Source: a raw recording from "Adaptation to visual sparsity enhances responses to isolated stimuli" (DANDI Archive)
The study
The authors use two-photon imaging of genetically targeted optic-lobe neurons in living, head-fixed flies viewing light and dark patterns, to ask whether and how responses depend on stimulus sparsity, that is, whether contrast changes are rare and isolated or dense.

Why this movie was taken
It is one of many recordings across cell types and flies; nobody chose it for what it shows, and it may be uneventful. L1 lamina neurons (input to the ON pathway) express GCaMP6f (brighter = more calcium) in a female aged 2-7 days. One optical plane. Top: fluorescence, background-subtracted. Bottom: difference from each pixel's clip median (grey none, white brighter, black dimmer). First minute of 15 min; 195 frames, each averaging 4 raw frames, about 0.31 s apart at the stated 13 frames/s (the file also carries a conflicting 3). Stimulus identity and timing are not recorded; no scale. Smoothed, enlarged 2x, fixed contrast. Alignment jumps were undone in 6 raw frames; remaining whole-image jumps are not neural. Paired black and white edges may be tissue motion, faint stripes stray stimulus light, speckle photon noise. Motion and bleaching otherwise uncorrected by the preparers.

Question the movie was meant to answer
Does L1 calcium change during visual stimulation, where and when, and can such changes be told from motion or stray light?

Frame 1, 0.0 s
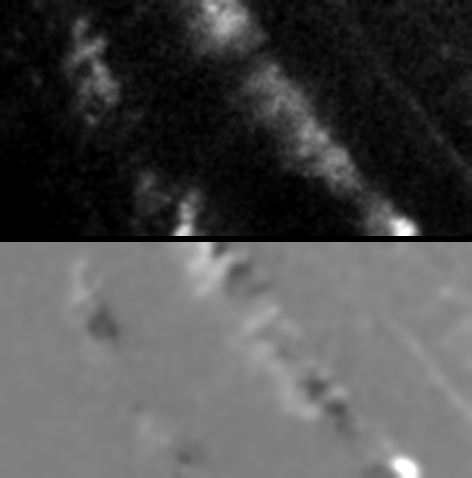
L1 neurons carry photoreceptor signals from the lamina into the medulla, one per retinotopic column, so neighbouring terminals sample neighbouring points in space. Photoreceptors R1-R6 release histamine in light, which opens chloride channels on L1. Other work shows that light therefore hyperpolarizes L1 and lowers terminal calcium, while darkening raises both. L1 releases glutamate, which inhibits Mi1 and other ON-pathway partners, so a light-driven fall in L1 output frees them to respond. The experiment asks whether this signal depends on how rare or dense contrast changes are.

The GCaMP6f-filled arbors form a broad, segmented band and a fainter, patchy row beside it, probably L1's two terminal layers, M1 and M5, though this plane does not show which is which. Resting calcium and indicator level together set this brightness, so a bright arbor is not necessarily an active one.

The tissue appears displaced from its typical position: the main band is brighter than its median along one flank and darker along the other, and the patchy row has a similar pairing. The strongest excess is in one compact spot at the band's cropped end. It could be raised calcium, or bright tissue shifted into view; a single frame cannot decide, and no stimulus response can yet be claimed.

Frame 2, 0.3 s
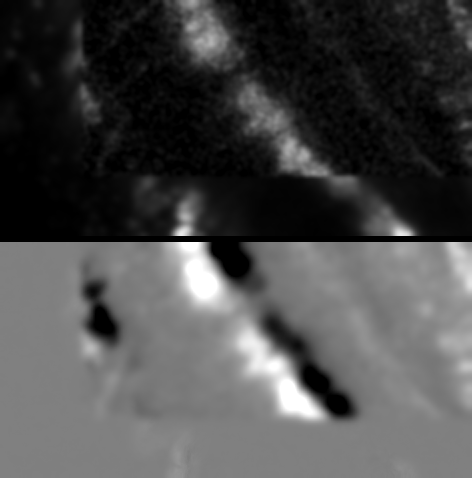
L1's terminals give no readable calcium response here, because the labelled tissue is displaced in the image. Segments of the main band keep their order and roughly their brightness, but lie to one side of their usual positions. The result is a continuous bright flank beside an equally continuous dark one, and the faint line beyond the band is offset the same way. Light or darkness reaching L1 would change GCaMP6f brightness within the arbors, not carry their outline sideways. Brain movement or a residual alignment jump is the likelier cause, although a small calcium change could be hidden beneath it.

The patchy row's dark spots probably have the same origin, cut off by a sharp, unnaturally smooth border. The band's cropped end also lies in a smooth, nearly difference-free strip, probably filled in during alignment. The earlier bright spot's disappearance is therefore not evidence that calcium fell. The patchy signal at the far edge may be tissue normally outside the field.

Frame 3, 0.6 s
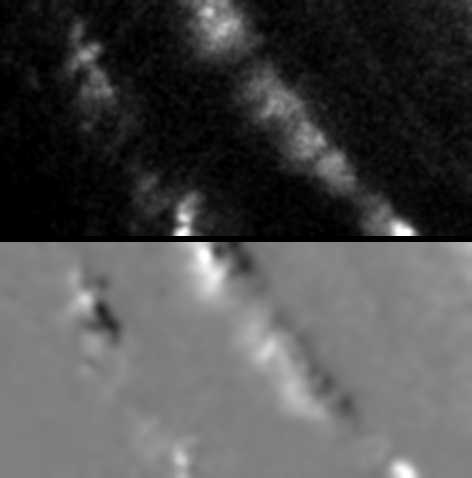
The L1 arbors move most of the way back toward their usual positions, which supports brain movement or an alignment jump over a calcium change. The band's segments return in the same order without clear brightening or dimming, and the paired excess and deficit along its flanks weaken together. The patchy row reappears, and the extra signal at the far edge leaves, as expected if outside tissue had been shifted into view. A weak offset remains, so small calcium changes along the flanks are still unreadable.

The cropped ends of the band and the patchy row are both brighter than their medians, without clear dark partners. The band's spot is back where it was at the start, so its absence in the last frame was probably only the filled-in strip. Raised L1 calcium is possible there, but slightly shifted tissue at the field's edge could do the same, so neither spot counts as a visual response yet.

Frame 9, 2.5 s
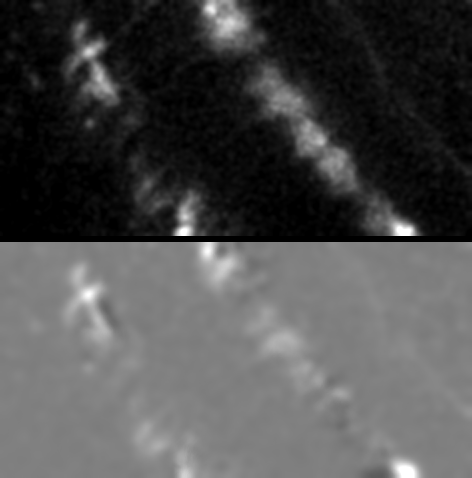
The L1 arbors settle by 0.9 s and then hold nearly still, so calcium becomes easier to read: the terminals seem to sit in a steady raised state, with no distinct transient. As the motion ends, the long paired edges give way to an excess within the arbors. From 1.5 to 2.5 s the upper patchy row is 30 to 37% above its median and its looped stretch about 65% or more, while the upper band gains 20 to 35% and its lower segments almost nothing. The row's excess does not decline, so early fluorescence before bleaching is a poor explanation there. Darkness, with little histamine reaching L1, would keep calcium raised in this way, although a slightly different focal depth could also contribute. A fine line beyond the band, possibly a neurite or tissue boundary, becomes clearer by 2.5 s, which hints at a small change in plane.

The bright spot at the band's cropped end stays raised throughout, and now has a dark neighbour. That favours displaced tissue over a brief calcium response, although sustained calcium is not excluded.

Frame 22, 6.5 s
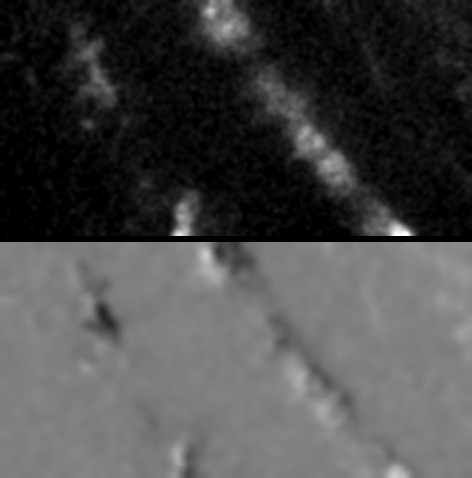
L1 terminals probably leave a sustained raised-calcium state and then complete one full rise and fall, the first candidate for a visual response. The patchy row stays about a third above its median through 3.7 s, drops to about 30% below it by 4.6 s, rises sharply at 5.2 s, peaks 57% above at 5.5 s and falls again between 5.8 and 6.5 s. The upper band moves at the same times, less strongly. Light-driven hyperpolarization of many L1 columns would lower calcium in both terminal layers together, and darkening would raise it. The background is about 30% grainier in both dim phases, as stray stimulus light would predict, though no stimulus record can confirm this.

By 6.5 s the band has a bright flank beside a dark one, so some displacement persists. The fine line beyond it stays visible through both dim phases, losing only part of its contrast, and the lower band segments barely change, so a focal shift explains the row's large swing poorly. The rapid recovery also argues against bleaching. The cropped-end spot fades more gradually, which suits drift or bleaching there.

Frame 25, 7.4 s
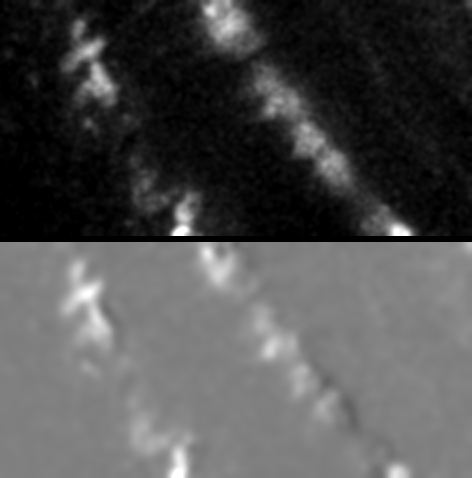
L1 calcium probably rises abruptly again in many terminals between 7.1 and 7.4 s, about 2 s after the rise at 5.2 s and to the same height. The patchy row stays below its median through 7.1 s, its deficit partly easing, then reaches 59% above it within one 0.31 s step. The looped stretch reappears, and the row's cropped end brightens too. The main band gains a smaller proportion, mainly in its uppermost and second segments. The arbors barely shift sideways, and the row's gain has little matching deficit, so lateral displacement alone cannot explain it.

Darkening would be expected to reduce histamine release onto L1, depolarizing its terminals and admitting calcium. Recovery after light would look similar, but the background becomes less grainy with the rise, as a dimmer stimulus would predict. The dark flank lingering along the lower band shows some residual offset, and a focal shift could also reveal the loop. However, the fine line beyond the band changes far less than the row, so it gives only weak evidence of defocus. The band's cropped-end spot changes little.

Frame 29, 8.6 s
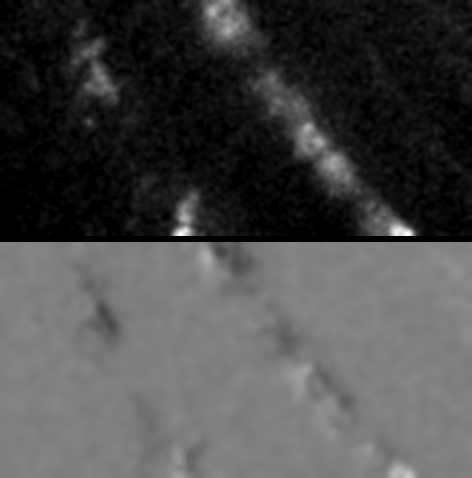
L1 terminals probably hold raised calcium for about 0.6 s, then lose it quickly. The patchy row stays well above its median through 8.0 s, drops sharply by 8.3 s and lies partly below it by 8.6 s; its looped stretch nearly vanishes again. The main band's upper and middle segments lose their excess too, while the lower segments change little. An abrupt rise, plateau and fall shared by both layers fits darkening followed by light, when renewed histamine release would hyperpolarize L1 and close its calcium channels. The two-step fall could include calcium clearance and GCaMP6f's own decay.

The arbors dim largely in place, so sideways motion is not the main cause, although paired edges on the band show a residual offset. The background grows grainier as the row dims, as in the earlier dim phases, so stray stimulus light may mark the bright periods. However, the fine line beyond the band is clearer at 8.0 s and then fades, which keeps a focal shift possible.

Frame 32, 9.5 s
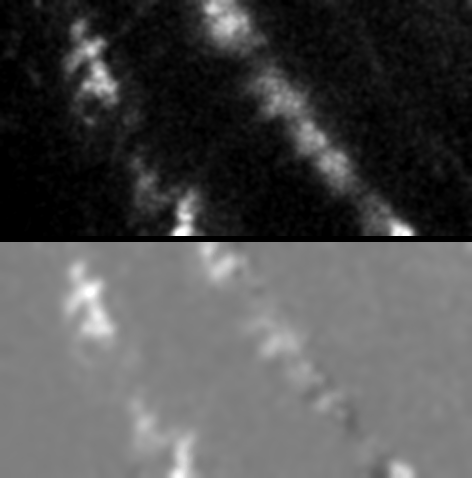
L1 terminals probably enter a third calcium rise, which makes a repeating visual drive more likely. The patchy row remains below its median at 8.9 s, rises about 26% above it by 9.2 s and 72% above by 9.5 s. Its loop and the faint arbor near its cropped end reappear, and the main band again gains mainly in its uppermost and second segments. These are the same regions that brightened at 5.2 and 7.4 s, about 2 s apart, so the same columns may be darkening again, with less histamine release letting L1 depolarize. Averaging across the onset could make the first step look small.

The arbors brighten in place without a matching deficit, which argues against sideways motion, and the background turns less grainy by 9.2 s, consistent with less stray light. Yet a recurring focal shift could reveal the same faint arbors. The lower band's dark flank and the dark neighbour of its cropped-end spot still look like displacement.

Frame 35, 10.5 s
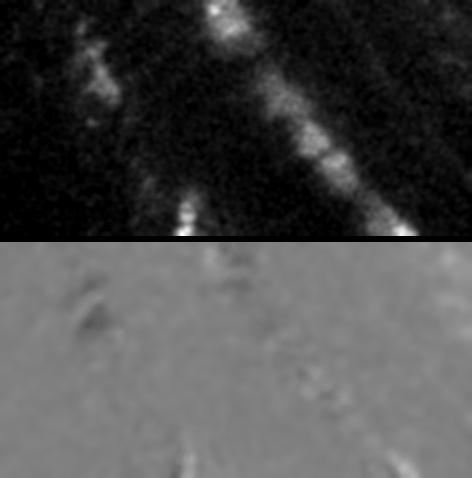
L1 terminals probably complete a third calcium episode much like the two before it. The patchy row stays high through 9.8 s, weakens modestly by 10.2 s, then falls in one step to slightly below its median at 10.5 s. The faint arbor near its cropped end almost disappears, and the main band's uppermost and second segments lose their excess while the lower ones barely change. The last two plateaus each last about 0.6 s, and the rises at about 5.2, 7.4 and 9.5 s are roughly 2 s apart. That regularity suits alternating dark and light better than random brain movement: returning light would restore histamine release, hyperpolarize L1 and close its calcium channels.

The background grows grainier again with the fall, consistent with stray stimulus light, though this cannot prove timing. Small paired edges in the row and the band's cropped-end spot still indicate displacement. The fine line beyond the band loses little contrast with the fall, so a periodic focal shift is possible but weakly supported.

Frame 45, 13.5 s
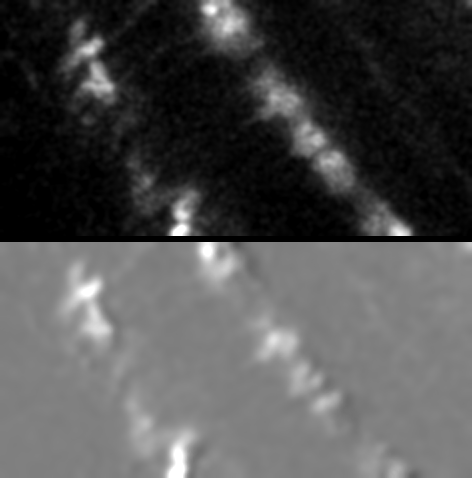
L1 terminals probably go through a fourth calcium episode and begin a fifth. The patchy row stays below its median through 11.1 s, is about 50% above it from 11.4 to 12.0 s, drops below it at 12.6 and 12.9 s, then is high again by 13.5 s. The loop returns each time and the main band's uppermost and second segments gain too, so the same columns seem to repeat one cycle about every 2.05 s. Alternating dark and light would do this, with histamine release from photoreceptors falling and then returning. The background is grainier in the dim phases again, as stray stimulus light would predict.

The arbors also creep sideways, leaving paired edges along the band in dim and bright phases alike, so this displacement does not set the cycle. A thin oblique process, perhaps an L1 axon, shows only in the bright phases; calcium could reveal it, but so could a rhythmic focal shift.

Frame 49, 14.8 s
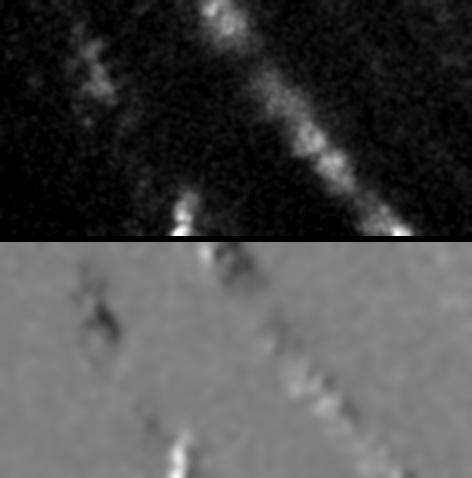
L1 terminals probably end their fifth calcium episode, again with a short plateau and a rapid fall. The patchy row stays high through 13.8 s, weakens slightly by 14.2 s, drops sharply by 14.5 s and lies about 30% below its median by 14.8 s. The loop and the thin oblique process fade with it. The fall comes about 2 s after the previous one and the background grows grainier again, so returning light, renewed histamine release and L1 hyperpolarization remain the best explanation. The further dimming after the main drop fits calcium clearance and GCaMP6f decay.

The main band's uppermost and second segments fall from excess to deficit, while the middle and lower ones keep a weak excess beside a dark flank. Those columns may be driven less, but the lingering offset could also mask their fall. The row's cropped end dims clearly with the cycle yet stays raised, so it carries calcium signal as well as displacement. The band's cropped-end spot changes little from one phase to the other. A rhythmic focal shift is still not excluded.

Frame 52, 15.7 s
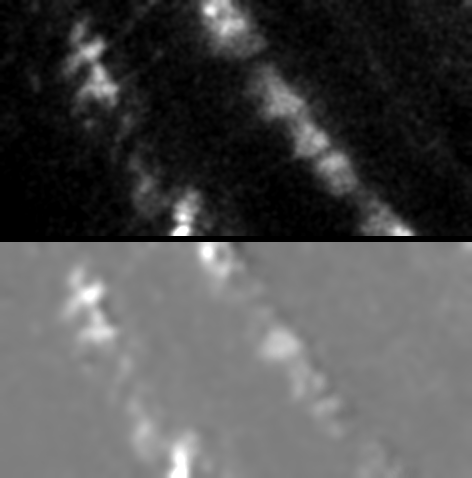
L1 terminals probably enter a sixth calcium episode. The patchy row stays below its median through 15.1 s, rises by 15.4 s and reaches about 60% above it by 15.7 s, about 2 s after the previous rise. Darkening would do this by reducing histamine release and depolarizing L1. The background becomes less grainy as the arbors begin to brighten at 15.4 s, so added stray light cannot produce the gain itself.

The row and upper band still have dark edges at 15.4 s, but these shrink by 15.7 s as the excess grows, so some displacement relaxes alongside the calcium rise. The uppermost band segments go from deficit to mostly excess and the second segment gains strongly, whereas the segments farther along barely change. Neighbouring columns may therefore be driven unequally, perhaps because they view different parts of the stimulus, although a tilted focal shift could look similar. The loop and thin oblique process reappear, as in earlier bright phases. The row's cropped end brightens again, but the band's cropped-end spot dims slightly and does not join the rise.

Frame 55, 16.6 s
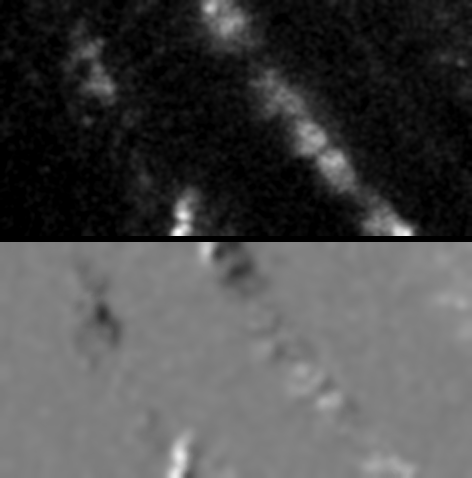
L1 terminals probably end their sixth calcium episode. The patchy row stays raised but weakens through 16.0 and 16.3 s, then falls abruptly at 16.6 s, to about 27% below its median. The sharp falls at 6.5, 8.3, 10.5, 12.6, 14.5 and 16.6 s keep a cycle of about 2 s. Returning light, renewed histamine release and L1 hyperpolarization would explain this. The sag at 16.3 s is probably frame averaging across the onset of the fall, because the background is already grainier in that frame.

The uppermost band segment drops into deficit and the strongly raised second segment returns near its median, while those farther along keep a weak excess. Neighbouring columns thus still seem unequally driven, though small paired edges show residual displacement. The band's cropped-end spot does not dim with the fall, so it gives no sign of the calcium cycle. The row's end dims but stays raised beside a dark edge, so displacement contributes there.

Faint patches far beyond the band brighten briefly with the fall, as they have at earlier falls. Their source is unclear, but their timing ties them to the cycle.

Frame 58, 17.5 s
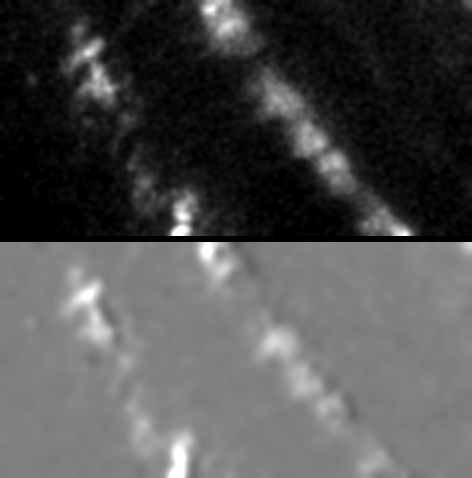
L1 terminals probably begin a seventh calcium episode, with most of the rise inside one 0.31 s step. The patchy row stays below its median through 17.2 s, then is about 54% above it along its length at 17.5 s, and its loop and the arbor near its cropped end return. This is about 2 s after the previous rise, as repeated darkening, reduced histamine release and L1 depolarization would predict. Earlier rises that took two steps may only reflect where the onset fell within an averaged frame, rather than a slower response.

The uppermost band segment goes from deficit to partial excess and the second one gains clearly, while those farther along, already slightly raised and dark-flanked by 17.2 s, change little. Their excess is therefore probably displacement. The background becomes less grainy as the terminals brighten, so added stray light is not the source. The faint patches beyond the band fade after the fall, then brighten weakly again with this rise. They therefore seem to follow both kinds of switch, unlike L1, and a rhythmic focal shift that simply hides or reveals them fits poorly.

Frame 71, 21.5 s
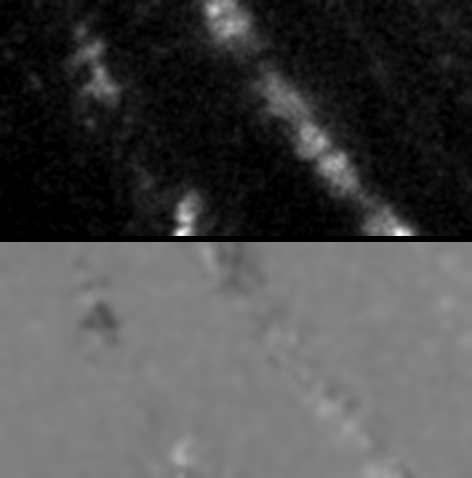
L1 terminals probably hold their seventh calcium episode for about 4 s, roughly two cycles instead of half of one. The patchy row, its loop and the thin oblique process remain raised at 18.8 s, after the next fall was due, and the row stays high through 21.2 s. By 21.5 s it lies below its median. Extended darkness, with little histamine reaching L1, followed by light would fit: the background keeps the low graininess of the earlier bright phases of the terminals and turns grainier only with the fall. The drive therefore departs from a strict 2 s alternation, which weakens the case for a periodic focal shift, though a longer one is possible.

The row's excess sags from about 54% to 26% before the fall, while the second band segment stays about a third above its median. Other work found that L1 calcium combines a transient contrast response with a sustained component that is higher at lower luminance (PMC8967382), which would produce such a sag and plateau. Bleaching alone would not explain the sharp drop. The lower band keeps a weak excess at 21.5 s, still probably displacement.

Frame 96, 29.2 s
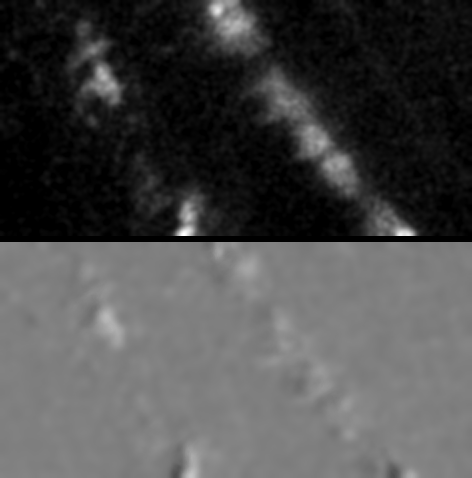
L1 terminals probably climb slowly out of a low-calcium state and then give one brief, sharp response at 27.1 s. The patchy row rises gradually from about 30% below its median at 21.8 s to slightly above it by 24.6 s, as adaptation to a new, steady light level would allow. The background then keeps a graininess between that of the earlier dim and bright phases, so mean light may be intermediate. The row next jumps from 17% above its median at 26.5 s to 59% at 27.1 s, and is back near the median by 27.4 to 27.7 s. The loop and the upper band rise and fall with it. A short darkening of these columns would depolarize L1 this way, and L1 in a second fly peaks at the same recording time, which favours the stimulus over tissue motion.

Faint patches beyond the band brighten from 27.4 to 28.3 s, just after the L1 response. The row's small later excess, about 15% at 28.3 to 29.2 s, may be partly displacement: the main band has a bright and a dark flank at 28.0 s, and the row's cropped end is plainly offset at 29.2 s.

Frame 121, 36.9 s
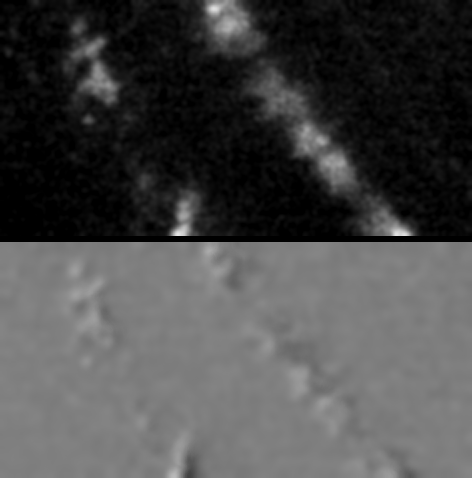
L1 terminals give no calcium episode here. The patchy row is only about 14% above its median at 29.2 s, drifts down to it by 32 to 33 s and then stays within 10% of it through 36.9 s. The loop and upper band behave alike, with no abrupt rise or fall in between. The 2 s alternation has therefore stopped, and the background keeps the same intermediate graininess, as it would under steady mean light. Without changes in contrast, histamine release would stay constant and L1 would hold a steady membrane potential and calcium level. The slow decline could be adaptation, gradual loss of signal through bleaching, or drift through the focal plane.

Displacement reverses meanwhile: the row's cropped end is dark then bright across its width at 29.2 s, but bright then dark by 36.9 s, and the main band gains matching paired edges. The row's small excess at 36.9 s is therefore mostly moved tissue, not a new calcium rise.

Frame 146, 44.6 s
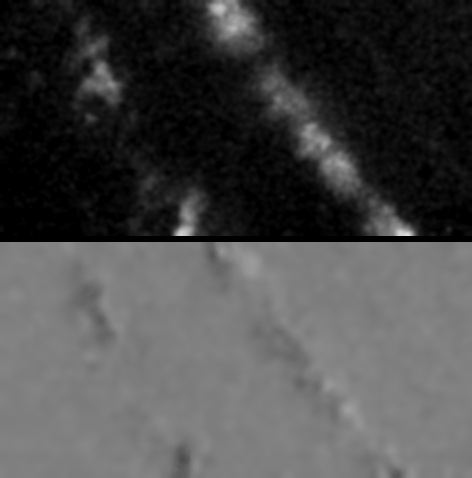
L1 terminals probably give one brief, strong calcium response between 39.7 and 40.6 s, in an otherwise quiet stretch. The loop brightens first, reaching 68% above its median at 40.0 s when the upper row is at 28%. The upper row peaks one frame later, at 40.3 s, with its farthest arbors more than doubled, while the loop is already falling. The uppermost and second band segments join in, and all are back down by 40.6 to 40.9 s. A dark feature crossing visual space would reach neighbouring columns in turn, briefly reducing histamine release onto each. L1 in a second fly responds at 40.0 s too, so the stimulus is the likely cause. Faint patches beyond the band brighten from 39.7 to 40.6 s.

Afterwards the loop and the band's second segment drop at once below their earlier level and stay there to 44.6 s. Returning light could hyperpolarize L1 beyond its previous state, although a small shift of the tissue could add to it. The deficit at both cropped ends is slower and suits bleaching or focal drift, and by 44.6 s paired flanks along the band show renewed displacement.

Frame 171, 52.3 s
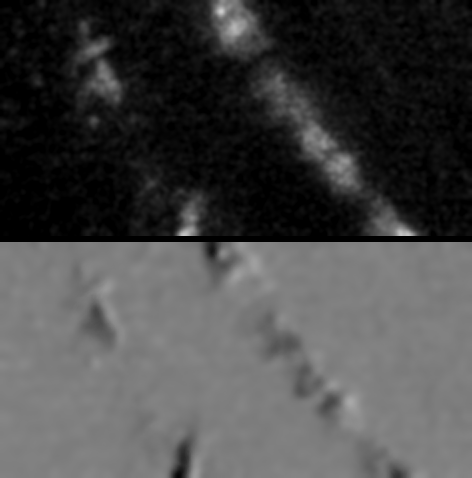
L1 terminals probably respond once, in a wave that runs along the patchy row from 46.5 to 47.1 s. The loop doubles in brightness at 46.5 s, with smaller gains in the row's cropped end and the band's second segment. The lower part of the upper row begins to rise at 46.8 s, and its farthest arbors peak at 47.1 s, when the loop has already fallen below its median. All have returned by 47.4 s. Because L1 columns map visual space, a dark edge or bar moving across the eye would depolarize them in this order. The row's cropped end and the band's second segment look dim at 47.1 s only because their own brief gain is over. L1 in a second fly shows the same order along its row within about one frame, which argues strongly against tilting tissue. Faint patches beyond the band brighten from 46.5 to 47.7 s, in both flies, so they too follow the stimulus.

From 49.8 s both layers stay somewhat below their medians, and the cropped ends lose signal slowly, as bleaching or focal drift would cause. By 52.3 s, paired edges along the band and row show renewed sideways displacement.

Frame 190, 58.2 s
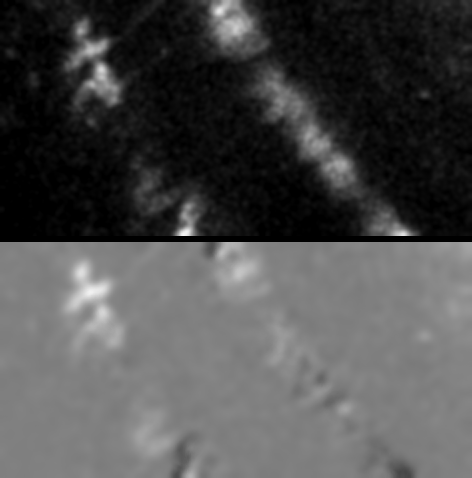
L1 terminals probably give two separate responses: a wave along the row at 56.6 to 57.2 s, then a sudden shared rise at 58.2 s. After a quiet stretch just below their medians, the farthest arbors of the upper row nearly double at 56.6 and 56.9 s. The loop does so at 57.2 s, when the upper row is already back at its median. This is the reverse of the order at 46.5 to 47.1 s, as a dark feature moving the opposite way across visual space would produce. L1 in a second fly also reverses its order at this time, so tilting tissue is an unlikely cause. Both parts of the row fall to or below the median by 57.8 s, and at 58.2 s the row, loop and uppermost band segment all rise within one step, as in a full-field darkening with little histamine reaching L1.

Faint patches beyond the band brighten with the wave and stay bright at 58.2 s; they accompany stimulus changes rather than the row's own state. The thin oblique process reappears at 58.2 s. The row's strong recovery shows that bleaching alone did not cause its quiet. The band's far cropped end stays below its median, so slow signal loss or displacement persists there.

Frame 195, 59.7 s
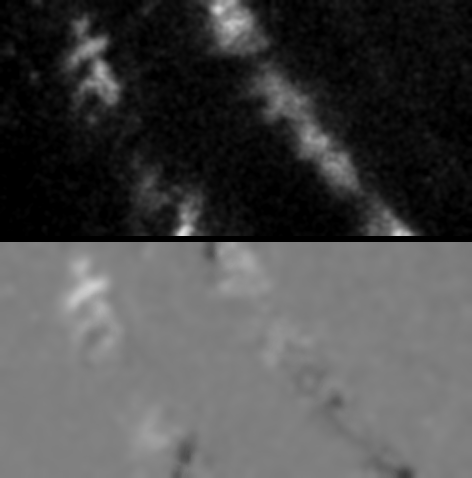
L1 terminals in the patchy row probably hold raised calcium for more than 1 s, then let it sag without a sharp fall. The row sags from about 60% above its median at 58.2 and 58.5 s to 37% at 59.7 s, and the loop and uppermost band segment stay raised too. The thin oblique process fades by 59.4 s. The background drops to the low graininess of the long episode at 17.5 to 21.2 s, so stray stimulus light has probably gone and the fly is again in darkness. Adaptation in L1 or its photoreceptor input could then cause the sag, as it may have there.

The faint patches beyond the band mostly vanish by 58.8 s while the row stays bright, so they mark the switch and not the sustained state. Middle band segments stay slightly below their medians. Their columns may be driven differently, but paired edges implicate displacement.

Over the minute, the repeated in-place rises of the first 21 s and the brief waves along the row near 40, 47 and 57 s are the best evidence for visually driven L1 calcium. Without a stimulus record, the exact stimulus remains inferred.

